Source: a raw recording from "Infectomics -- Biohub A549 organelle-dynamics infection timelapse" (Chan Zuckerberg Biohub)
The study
Live A549 human lung adenocarcinoma cells carrying a fluorescent organelle reporter are imaged over time by correlative label-free and light-sheet microscopy (Mantis), uninfected or infected with Zika or dengue virus. With this marker, 8 uninfected and 8 dengue fields were filmed.

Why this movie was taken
It is one field of the collection, which records organelles during infection; it was not chosen for what it shows. Cells received dengue virus at MOI 5. Top: fluorescence, green = TOMM20 (mitochondria), magenta = mCherry viral infection sensor. From general knowledge, not the record, such sensors are anchored in the endoplasmic reticulum and move into the nucleus once the viral protease cuts them. Bottom: label-free phase of the same field, one plane. 125 frames, 10 min apart, 4 h to 24.67 h after infection (if the archive's 'hours post perturbation' marks the first frame); 0.185 µm per pixel. Fluorescence is a projection that may not span the whole cell depth, shown with gamma 0.7 and fixed contrast; the brightest parts can saturate. Bleaching, drift and focus are uncorrected. Fields of one well can overlap.

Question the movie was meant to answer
Do the sensor's distribution, the mitochondria and the cells' shape and behaviour change over these hours after dengue virus exposure, and if so, when and in which cells?

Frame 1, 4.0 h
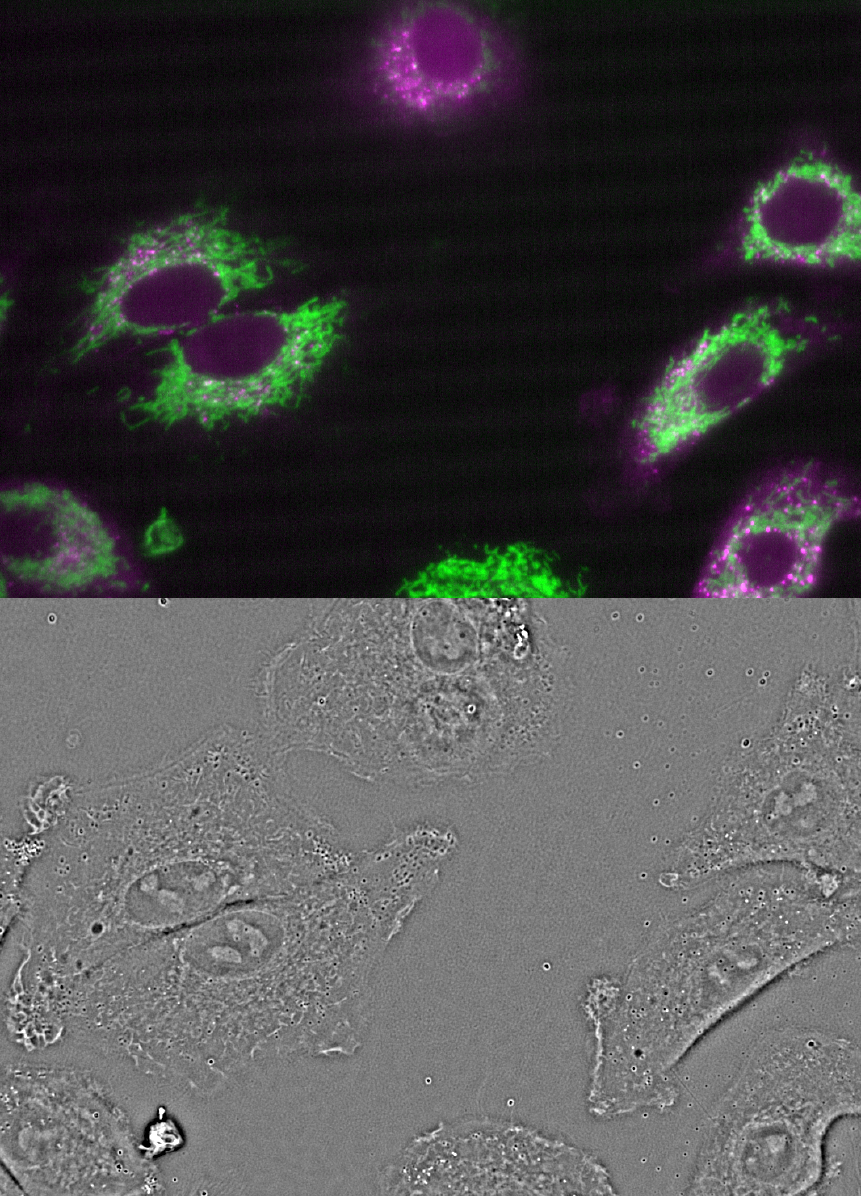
These A549 lung epithelial cells are in the early hours of a possible dengue infection. Dengue typically enters by endocytosis, and its RNA is translated at the ER into a polyprotein cut partly by the viral NS2B-NS3 protease. The sensor probably exploits that step: an ER-tethered mCherry is released and accumulates in the nucleus, so the nuclear-to-cytoplasmic balance in each cell is the readout. TOMM20, in the outer mitochondrial membrane, reports the mitochondrial network, which is shaped by fusion, fission and transport and which flaviviruses are known to remodel.

At 4 h the cells look healthy: they are spread flat, with ruffled edges, smooth oval nuclei and distinct nucleoli. Mitochondria form dense, thread-like networks around the nuclei, extending into finer peripheral tubules. The sensor sits in cytoplasmic haze and perinuclear puncta, perhaps lysosomes or reporter aggregates, with a faint nuclear signal in most cells. The uppermost cell has a brighter nucleus but also much sensor and little TOMM20, whereas the lowest central cell shows strong TOMM20 and almost no sensor, so reporter expression varies. That nuclear signal is best taken as each cell's baseline, since little viral protease is expected this early. A refractile, TOMM20-positive fragment at lower left is probably remains of a dead cell.

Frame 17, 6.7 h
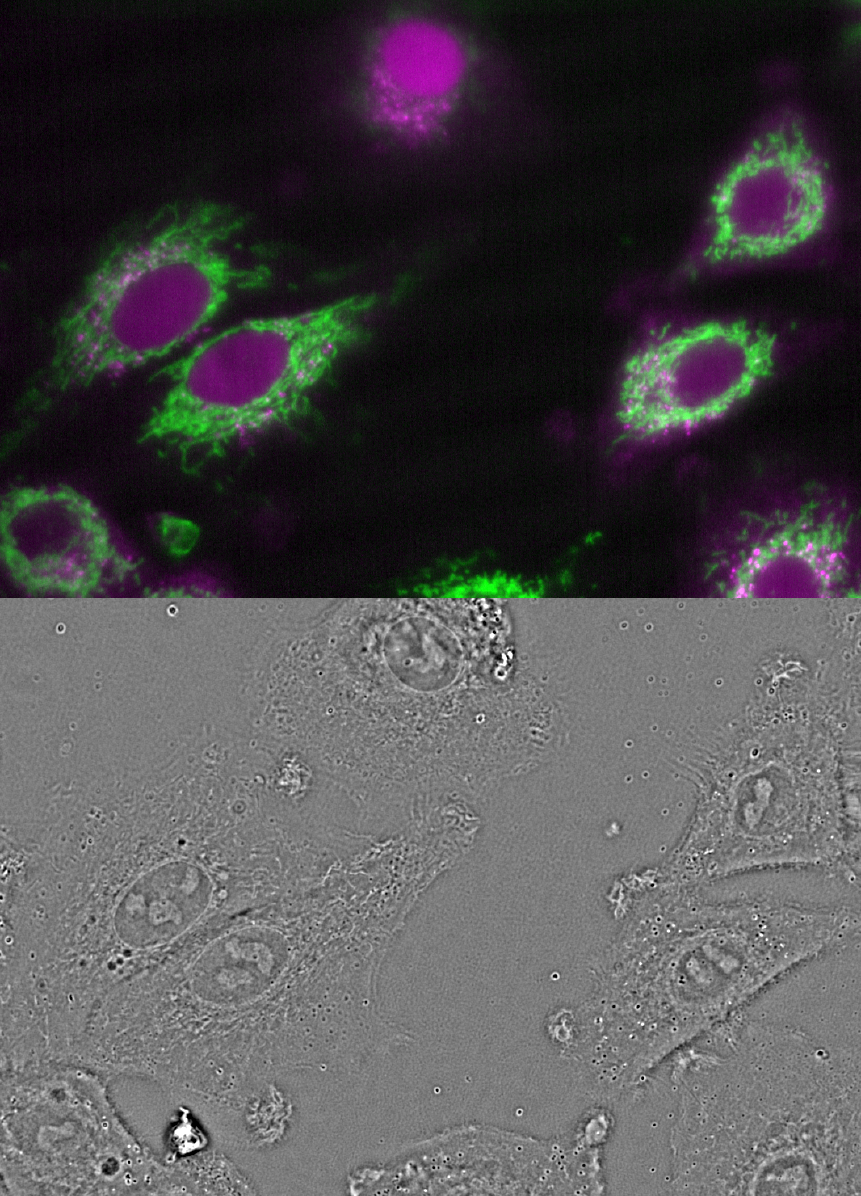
The uppermost cell is shifting its sensor from cytoplasm to nucleus. Its nuclear mCherry climbs steadily from about 4.5-5 h and has roughly doubled by 6.7 h, while its perinuclear puncta become less prominent, so the nucleus is now clearly brighter than the cytoplasm. That redistribution is expected if viral protease is releasing the sensor, although it is early for dengue: a similar ER-anchored reporter in U2OS cells began to move at about 8 h (PMC9640912). A change in cell height or focus could contribute. The granular patch below this nucleus also disperses by about 5.2 h, perhaps as clustered organelles or reporter aggregates break up; the refractile granules on its other side stay.

The response is already wider than this one cell. Both cells of the central pair roughly double their nuclear mCherry between about 5.5 and 6.7 h, and the right-hand pair rises more gently, its nuclei changing from darker than the cytoplasm to about equal with it. The lower-left nucleus stays dim, so timing differs between cells; virus uptake or reporter expression could explain that.

Mitochondria remain tubular throughout, with no obvious fragmentation. The cells keep ruffling and crawling, and the lower cell of the pair sends mitochondria into its lengthening protrusion, so neither shape nor motility yet suggests damage.

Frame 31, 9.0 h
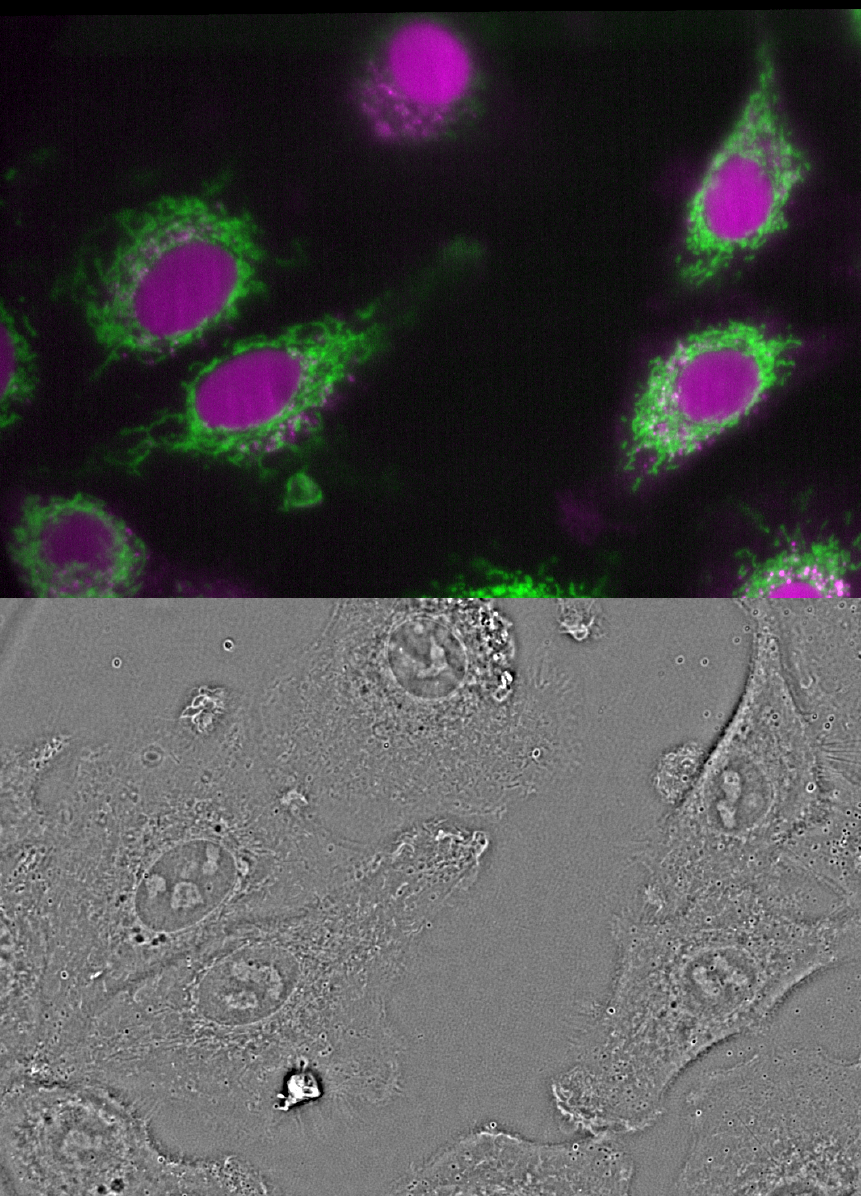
The two right-hand cells now release sensor into the nucleus quickly. Their nuclear mCherry had crept up to about twice its 4 h level by 7.5 h, then climbs steeply from about 8 h, most strongly in the upper cell, so that by 9 h both nuclei clearly exceed their cytoplasm. A slow start followed by a steep rise fits viral protease building up in each cell, later here than in the uppermost cell. The upper cell also narrows, and a thicker cell or compacted nucleus would brighten too, so its rise may be partly geometric.

The central pair's nuclei brighten more slowly, and the lower-left nucleus remains the dimmest although it has begun to rise. The uppermost nucleus stays bright; some puncta and the refractile granules beside it persist, so release does not empty every sensor-containing structure.

Mitochondria stay tubular, following each cell's changing outline rather than fragmenting. The lower right cell keeps relocating its ruffles, and nucleoli remain distinct, so sensor redistribution precedes any obvious damage.

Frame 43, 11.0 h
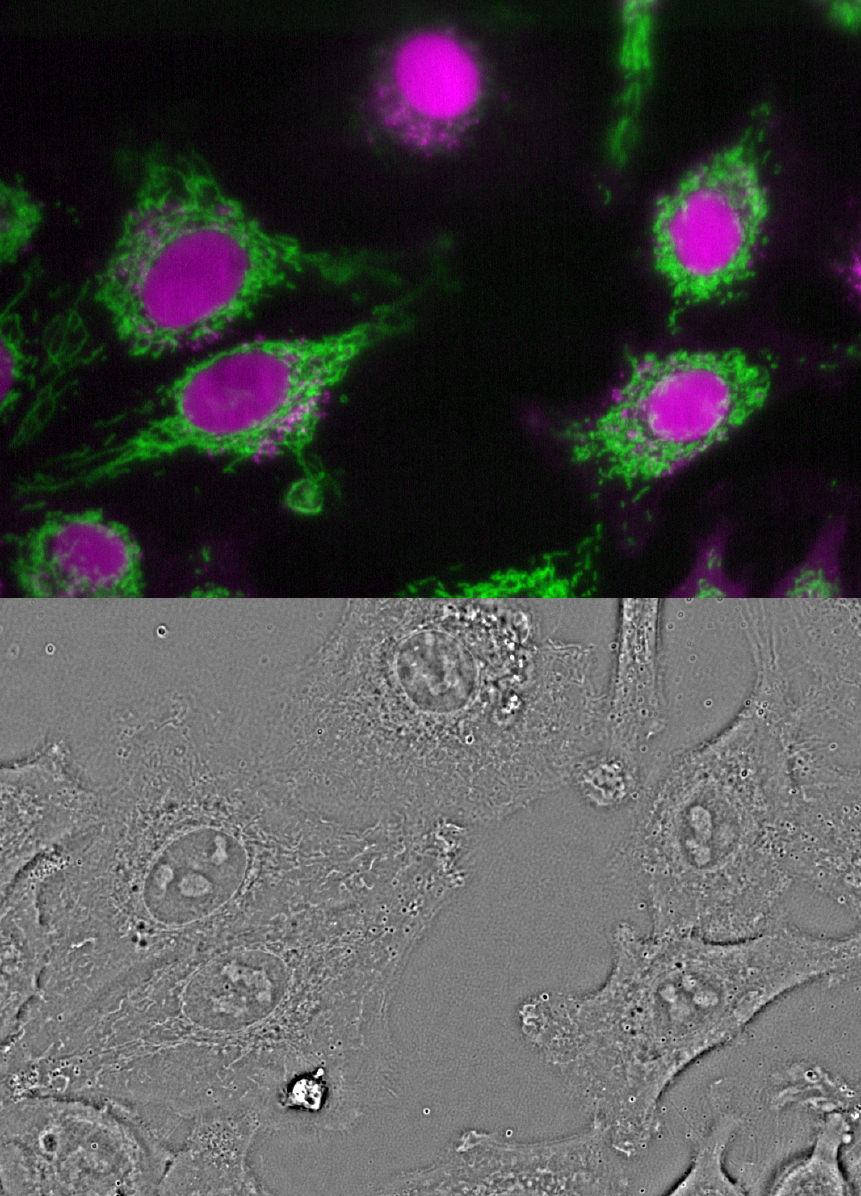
Sensor keeps accumulating in nuclei, now including the slowest cell. The right-hand pair clearly outpaces the central pair, whose nuclear mCherry is levelling off at a moderate value. The lower-left nucleus, dim until now, roughly doubles between 9 and 11 h, so it is late rather than unresponsive. Continued release by viral protease would explain this, with cells at different stages of infection. But the upper right nucleus also looks more compact, and mitochondria now overlap the lower right nucleus, so changing cell thickness may distort the gain.

Mitochondria follow cell shape. In the central pair they extend as long, aligned tubules into growing processes, probably along microtubules, while in the upper right cell they draw into a ring around the nucleus as its upper tail shortens. None of these networks has clearly fragmented. The lower right cell replaces its retreating lower tip with a ruffle-tipped protrusion, so it remains motile.

At the lower right edge, a cell with a sensor-bright nucleus very probably divides. Its sensor turns diffuse by 10.3 h, the cell is rounded on radiating retraction fibres by 10.5 h, two bodies stand in its place by 10.8 h, and both send out processes at 11.0 h. Loss of nuclear sensor just before rounding fits nuclear-envelope breakdown, though most of the cell lies outside the field.

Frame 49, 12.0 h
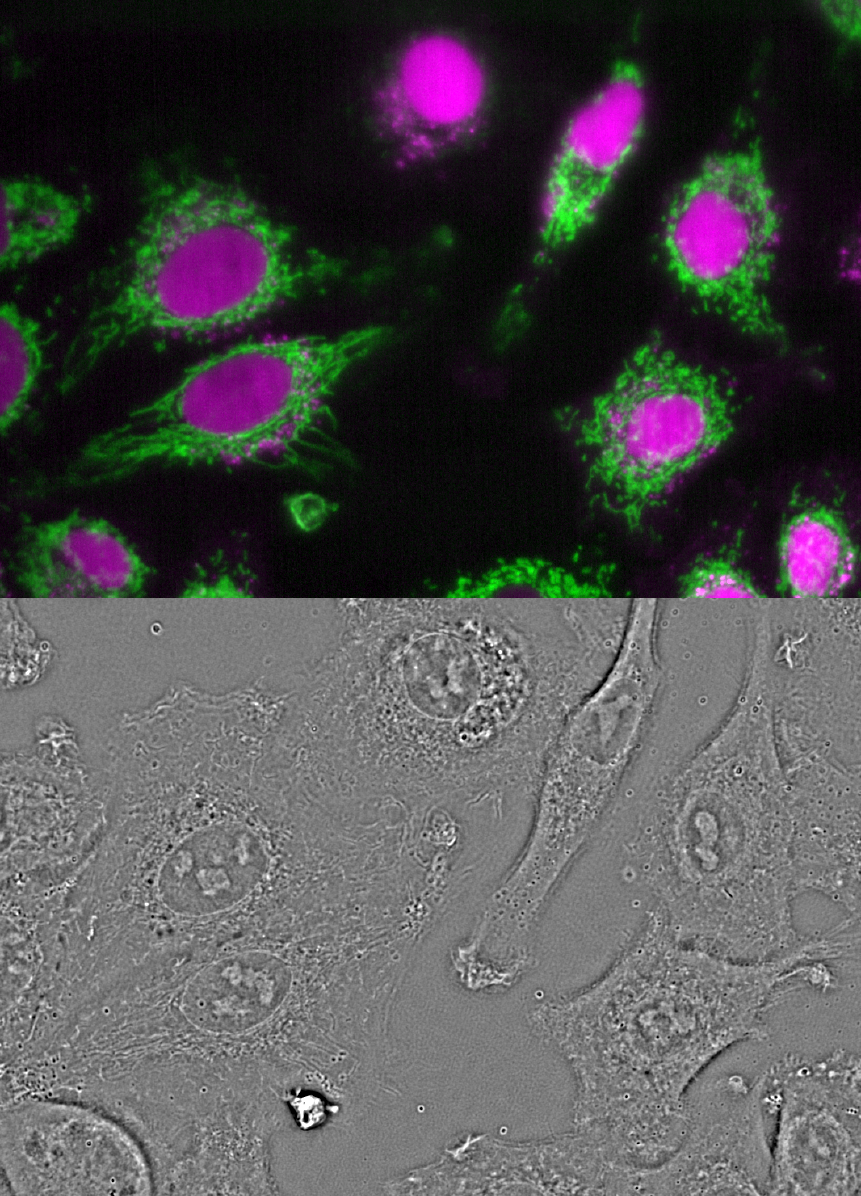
A new cell migrates into the gap between the uppermost cell and the right-hand pair, in a strongly polarised crawl. Its ruffled tip leads, mitochondria fill the shaft behind, and the nucleus enters from about 11.5 h already rich in mCherry. It is probably at a similar sensor-release stage to the right-hand pair, yet still fully motile, although its narrow, thick body would also brighten the signal.

The pair at the lower right edge behaves as mitotic daughters: nuclear sensor returns in both by about 11.3 h, and the right-hand one flattens and ruffles by 12 h. Their nuclei become strongly mCherry-positive with bright puncta around them, as expected if freed sensor were re-imported after division.

The lower right cell briefly sends mitochondria into a rightward process, then withdraws them by 11.8 h as it spreads polygonally. Its mitochondria now radiate as shorter tubules, perhaps through mild fission, but flattening or focus could separate them too. Nuclear sensor is roughly level in the central pair and rises only slowly in the right-hand pair and lower-left cell, so redistribution has slowed here.

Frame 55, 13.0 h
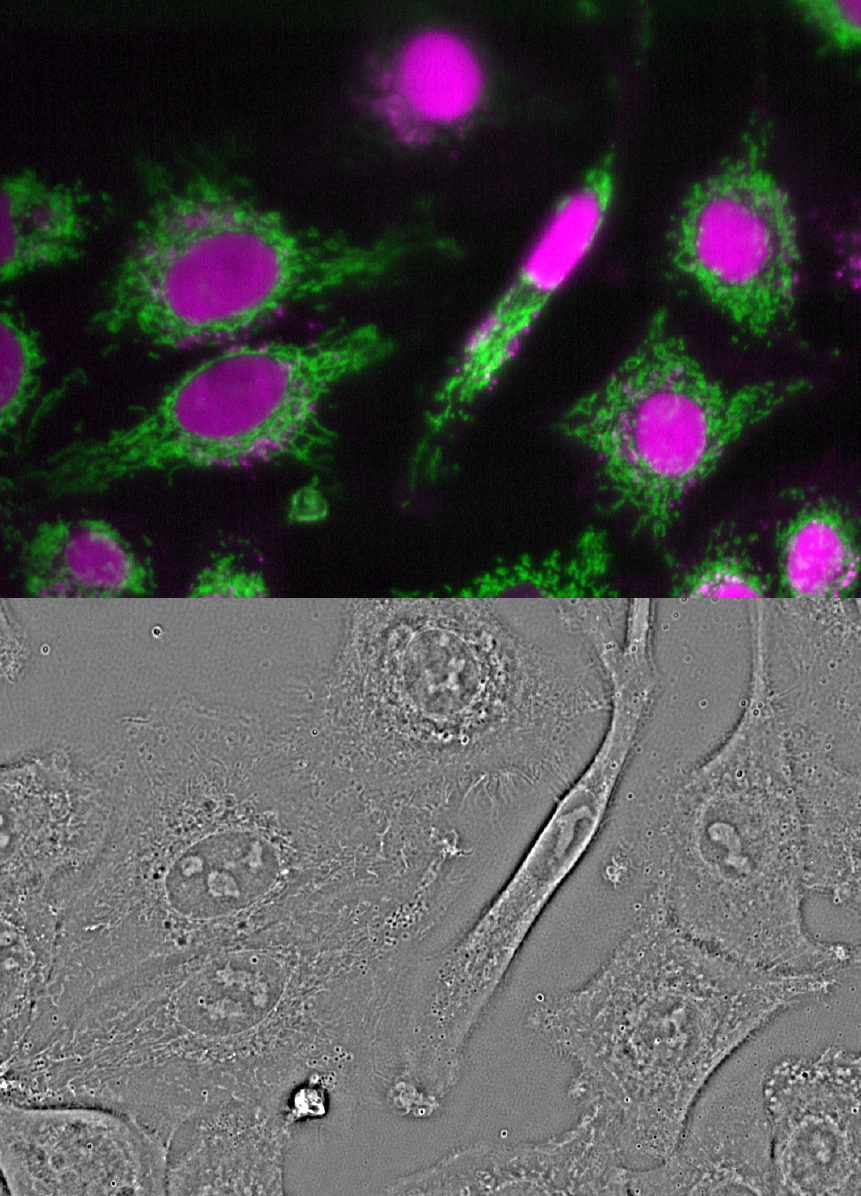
The newly arrived cell keeps crawling into the gap. Its ruffled tip advances steadily and its nucleus follows, while a long tail stays stretched behind. Its nucleus changes from oval to rod-shaped as the body narrows, probably squeezed by tension along the cell. Nuclear mCherry brightens, but the thicker, compacted nucleus could explain this without more cleavage. Mitochondria remain tubular and pack into the shaft ahead of the nucleus, aligned with travel.

The lower right cell's nucleus looks brighter and more uniform by 12.7 h, partly because overlying mitochondria move aside. Its mitochondria then re-enter the rightward process, so the withdrawal was reversible and fragmentation now seems less likely.

In the uppermost cell, the granular mass spreads from one side into a ring around the nucleus, perhaps through vesicle transport; its contents are unknown.

The central pair's nuclear sensor stays level. At the lower right edge, the speckles increasingly sit at the nuclear rim, so some of what I called nuclear sensor may be perinuclear puncta.

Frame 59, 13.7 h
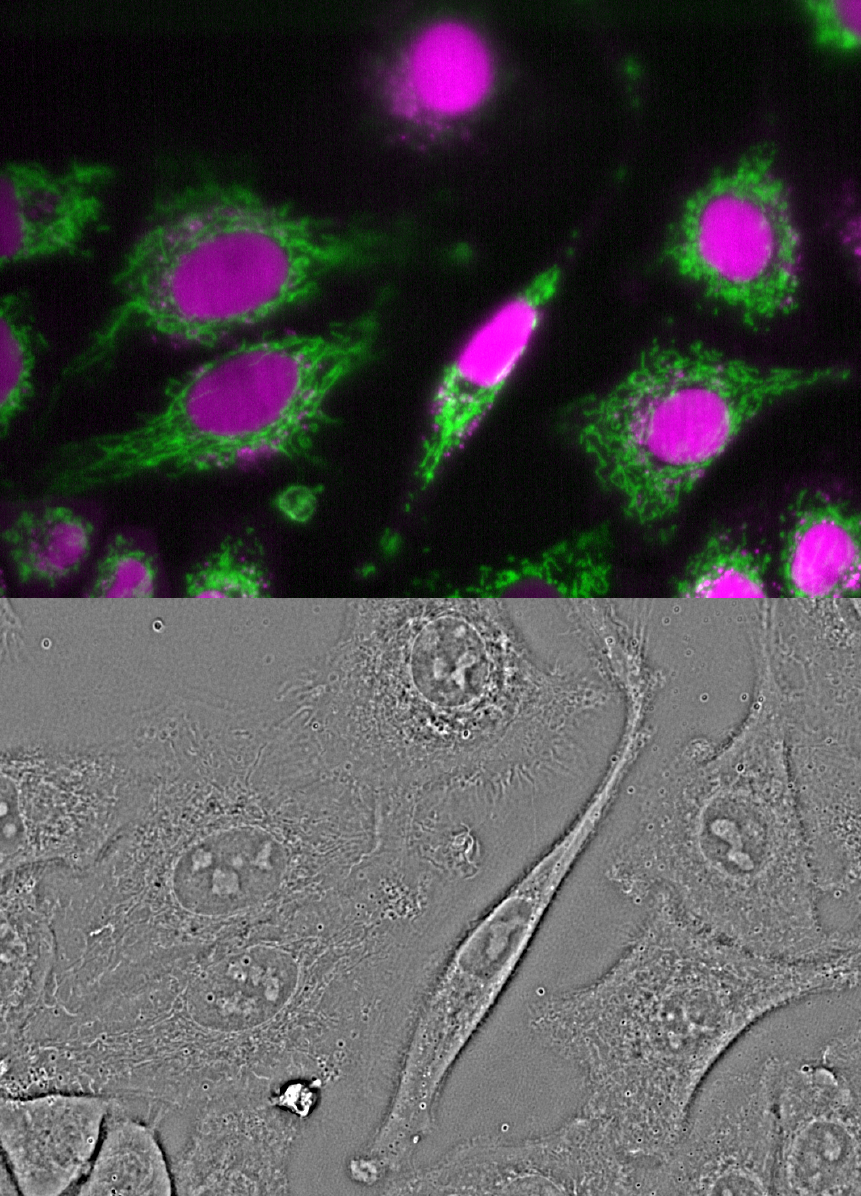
The lower-left cell divides, so its cell cycle is still running more than 9 h after virus exposure. It is already rounding at 13.0 h with sensor in the nucleus. By 13.2 h the sensor has spread through the cell, leaving a darker patch that is probably condensed chromosomes, as expected after nuclear-envelope breakdown. The cell cleaves by 13.5 h, and at 13.7 h two daughters each hold mitochondria and a small nucleus regaining mCherry. Such rapid return suggests re-import of an already soluble pool rather than fresh cleavage, and supports mitosis at the lower right edge. Division alone does not show whether this cell is infected.

The migrating cell pulls its nucleus forward while its tail thins and mitochondria string out and largely leave it. The nucleus relaxes from rod to oval, supporting squeezing as the cause.

The lower right cell lengthens its rightward process and moves its nucleus that way; its mitochondria are clearly long tubules, further weakening fragmentation. Nuclear sensor elsewhere stays level.

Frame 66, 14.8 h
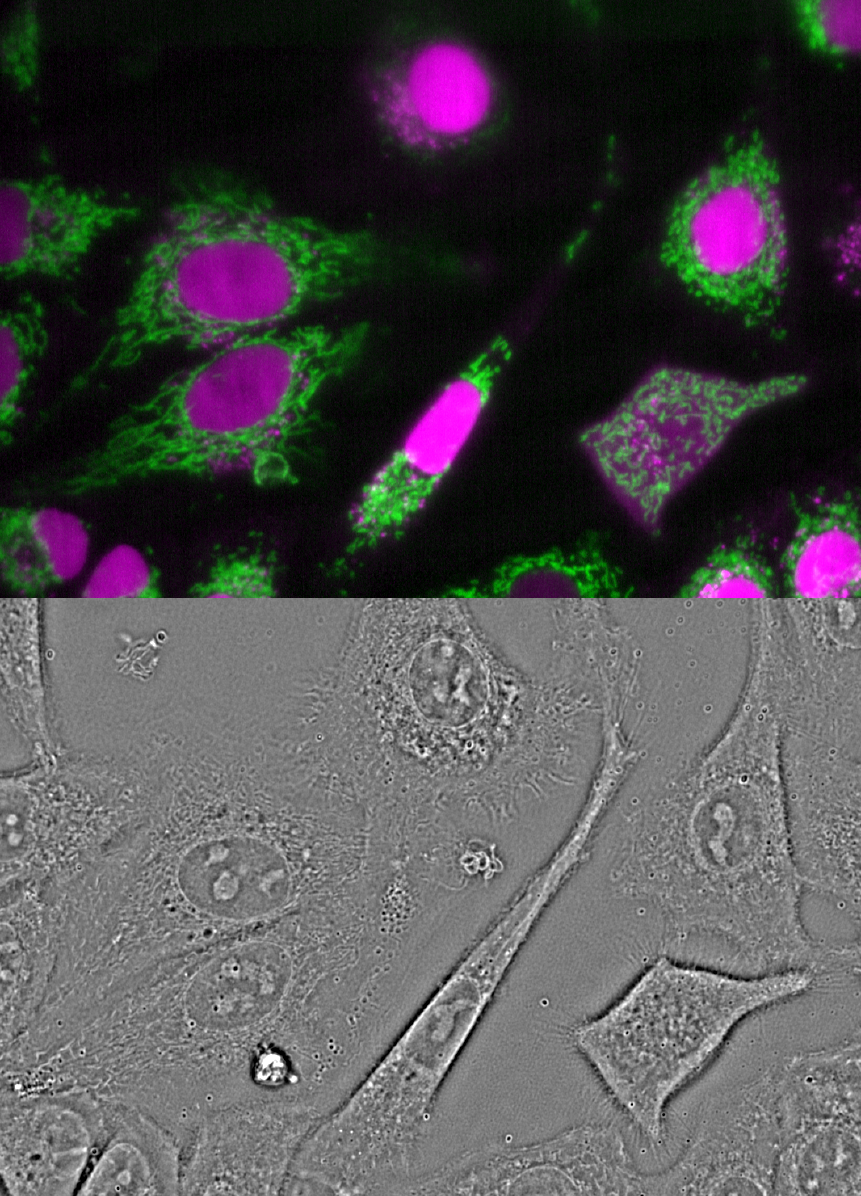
The lower right cell has probably entered mitosis. Its nucleus still holds concentrated mCherry at 14.7 h, but ten minutes later the sensor has spread through the cell, the nuclear outline and nucleoli are no longer visible, and the body has contracted into a thicker, angular shape. Nuclear-envelope breakdown would release a soluble sensor this way, so the loss need not mean that cleavage has reversed. In the same ten minutes its long, connected mitochondrial tubules break into short, separate pieces scattered through the cell, as in the fission that accompanies mitotic entry in other cells. Acute injury could also breach the nucleus, fragment mitochondria and shrink the cell; rounding and division would settle it.

The lower-left daughters flatten again as their nuclei enlarge and regain sensor, completing the re-import seen earlier.

The migrating cell carries its nucleus forward and fans its narrow tip into a broad lamella by 14.8 h, while a few mitochondria remain strung along its tail. It is probably gaining new adhesion at the front. Nuclear sensor stays roughly level in the central pair and uppermost cell.

